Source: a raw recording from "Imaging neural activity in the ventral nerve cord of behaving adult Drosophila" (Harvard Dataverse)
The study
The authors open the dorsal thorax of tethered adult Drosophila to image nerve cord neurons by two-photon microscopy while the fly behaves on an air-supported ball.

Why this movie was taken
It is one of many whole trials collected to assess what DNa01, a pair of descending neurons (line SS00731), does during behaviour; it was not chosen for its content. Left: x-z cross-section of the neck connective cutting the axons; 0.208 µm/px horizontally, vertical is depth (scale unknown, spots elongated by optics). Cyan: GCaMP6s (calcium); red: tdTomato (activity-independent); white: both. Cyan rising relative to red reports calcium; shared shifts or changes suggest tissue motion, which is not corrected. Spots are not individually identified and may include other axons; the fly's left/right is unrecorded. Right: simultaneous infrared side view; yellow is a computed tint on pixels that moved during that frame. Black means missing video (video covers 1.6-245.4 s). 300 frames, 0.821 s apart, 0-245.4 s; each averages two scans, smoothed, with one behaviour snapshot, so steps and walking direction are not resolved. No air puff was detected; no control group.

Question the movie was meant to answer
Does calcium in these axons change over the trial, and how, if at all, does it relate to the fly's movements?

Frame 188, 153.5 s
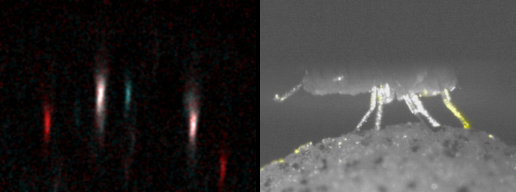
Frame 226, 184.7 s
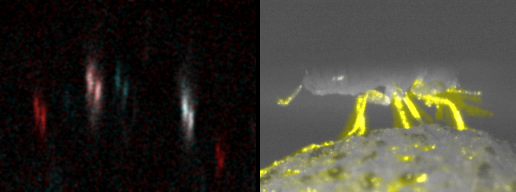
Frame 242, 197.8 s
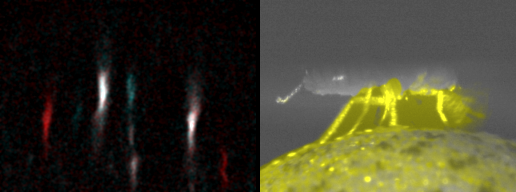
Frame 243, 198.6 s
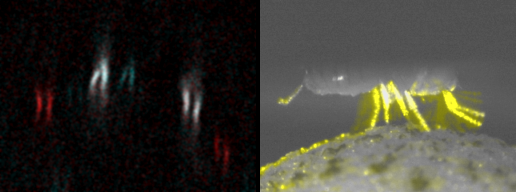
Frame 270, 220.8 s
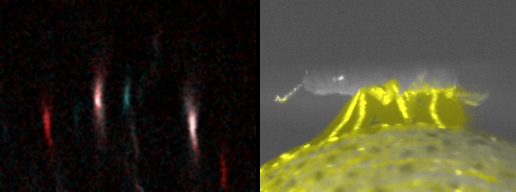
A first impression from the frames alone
One DNa01 candidate axon keeps high calcium while the fly stands, and the same side is high when walking returns. Seen: by 179.7 s the legs and ball are still. This axon stays GCaMP6s-rich at 182.2-183.1 s while its partner is tdTomato-tinged, and it is still high as legs move at 184.7 s and during walking at 187.1 s. At the long stops near 111-116 s and 153-158 s the same axon became tdTomato-dominated. Its decay here is less than half as fast, so indicator lag alone explains it poorly. Inference: one neuron may keep firing in a standing fly, holding a side bias into the next bout. Slower calcium clearance after a high peak, or small unseen posture or head adjustments, could also produce it.

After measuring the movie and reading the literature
Steering neuron calcium lingers in some stops
When one fly stopped walking, calcium in presumed steering axons fell clearly slowly in 5 of 29 measured decays, including the one flagged here, but this did not reliably predict which side was more active when walking resumed, and a second fly did not show it.

Not tested, because the data are absent: spike or voltage activity during the stop, and the direction of the next turn. What follows concerns calcium only.

DNa01 neurons are a left/right pair that carries walking and steering signals to the leg centres. At one stop (frames 219-223) the right-hand candidate axon's GCaMP/tdTomato ratio fell only from 1.11 to 0.88, while its partner was near 0.55. Unclipped pixels give the same curve. From a matched start, the same axon lost signal at 0.29/s in a long stop but at 0.12/s here, with non-overlapping noise intervals. The observation is confirmed.

It is not general. In this trial 2 of 17 decays are clearly slow, in the same fly's other trial 3 of 12, and in a second fly 0 of 6. That other trial is slow overall (9 of 12 with a time constant of at least 6 s), including in a 37-frame stop, which fits a trial-wide slowing of clearance as well as activity. Against clearance alone, the two axons sometimes part within the same stop (0.06 against 0.50/s), and decay rate is unrelated to starting height or recent activity. Leg reach, a crude measure of stance, does not predict it either, but one side view cannot exclude posture.

The reading I keep is a variable, partly one-sided residual drive in this fly's DNa01-candidate axons while it stands, at 0.45. The cause is untested. Averaging of two scans and smoothing apply equally to every stop, so they do not explain the contrast; few-point fits do limit it.

The claim that a side bias is held into the next bout is not supported. Standing and later asymmetry agree in sign in 20 of 27 stops, but slow left/right drift and lingering calcium produce that. With both removed the correlation is -0.01 in this trial and -0.02 overall. Asymmetry beyond passive decay predicts the next bout in fly 2 under one setting (rho 0.54) and not after drift removal (0.35, p = 0.11). One trial, 1641, is borderline (partial 0.54, p = 0.055), so a modest effect is not excluded.

The source paper links DNa01 to walking and ipsilateral turning and, in the passages read, does not analyse stops. The nearest known result is the latent steering drive in DNa02 of immobile, odour-stimulated flies. What is left as new is spontaneous retention in DNa01 candidates of one fly: a small new case of a known kind.

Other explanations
1. Slow calcium or indicator clearance, set by peak, history or trial. Probability 0.25. For: 9 of 12 decays in trial 1641 have tau of at least 6 s, including the right axon in a 37-frame stop (frames 264-300). Against: no dependence on start height or prior mean, matched-height contrast, and partners differing within the same stop.
2. Posture or unseen movement recruiting the cell. Probability 0.2; would still be neural activity. For: at this stop a leg is stretched far to image left, with small leg motion at frames 219-220. Against: a crude measure of leg reach does not predict decay (rho 0.22, p = 0.26, n = 29), and the main-trial stop at frame 73 has a similar reach (62 against 65 px) but decays at 0.31/s. Underside movement occurs in fast-decay stops too. Far-side legs and head cannot be judged.
3. Clipping, focus or tissue motion. Probability 0.05. Against: unclipped pixels agree, red is stable, partner in same frames.
4. Another labelled axon within the spot. Probability 0.05; untestable.

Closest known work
Nearest: PMC12279373 (opened). Voltage recordings: DNa02 hyperpolarises when the fly stops but still gives lateral odour responses during immobility ('latent steering drives'), and the authors say undetected postural change cannot be excluded. DNa01 resembles DNa02 in odour-evoked turning and predicts sustained, low-gain steering; an example shows both cells hyperpolarised in a brief stop. Same: lateral steering-cell activity in a stopped fly. Left as new: spontaneous, stop-to-stop variable retention in DNa01-candidate axons, by calcium, in one fly.
PMC12778575 (opened): DNa01 right-left calcium difference tracks rotation; stopped periods excluded from those maps.
PMC9605690 (opened): many descending neurons encode walking or turning, few resting; no DNa01 holding found in passages read.
PMC6197219 (opened): source.
PMC11446846 (abstract only): halting suppresses walking commands.

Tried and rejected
Clipping: rejected with unclipped pixels. Focus, bleaching, tissue motion: rejected by stable red and partner differences. Starting height, recent activity, stop length and leg reach as predictors of decay rate: none found, n = 29, non-independent decays. Side carry-over: raw link, lost after drift removal. Underside movement: not distinctive. Corrected from the first draft: slow decays are not confined to short stops (frames 264-300 in 1641). Not run: ball rotation and voltage.
Could averaging have made it? Each frame is a mean of two scans and smoothed, at fixed contrast with gamma. This is the same for every stop and cannot by itself slow one of them, but fits use only 3-5 points and x-z sections can mix neighbouring axons. The focal event was picked by eye, and is the first or second slowest of 17 in its trial.

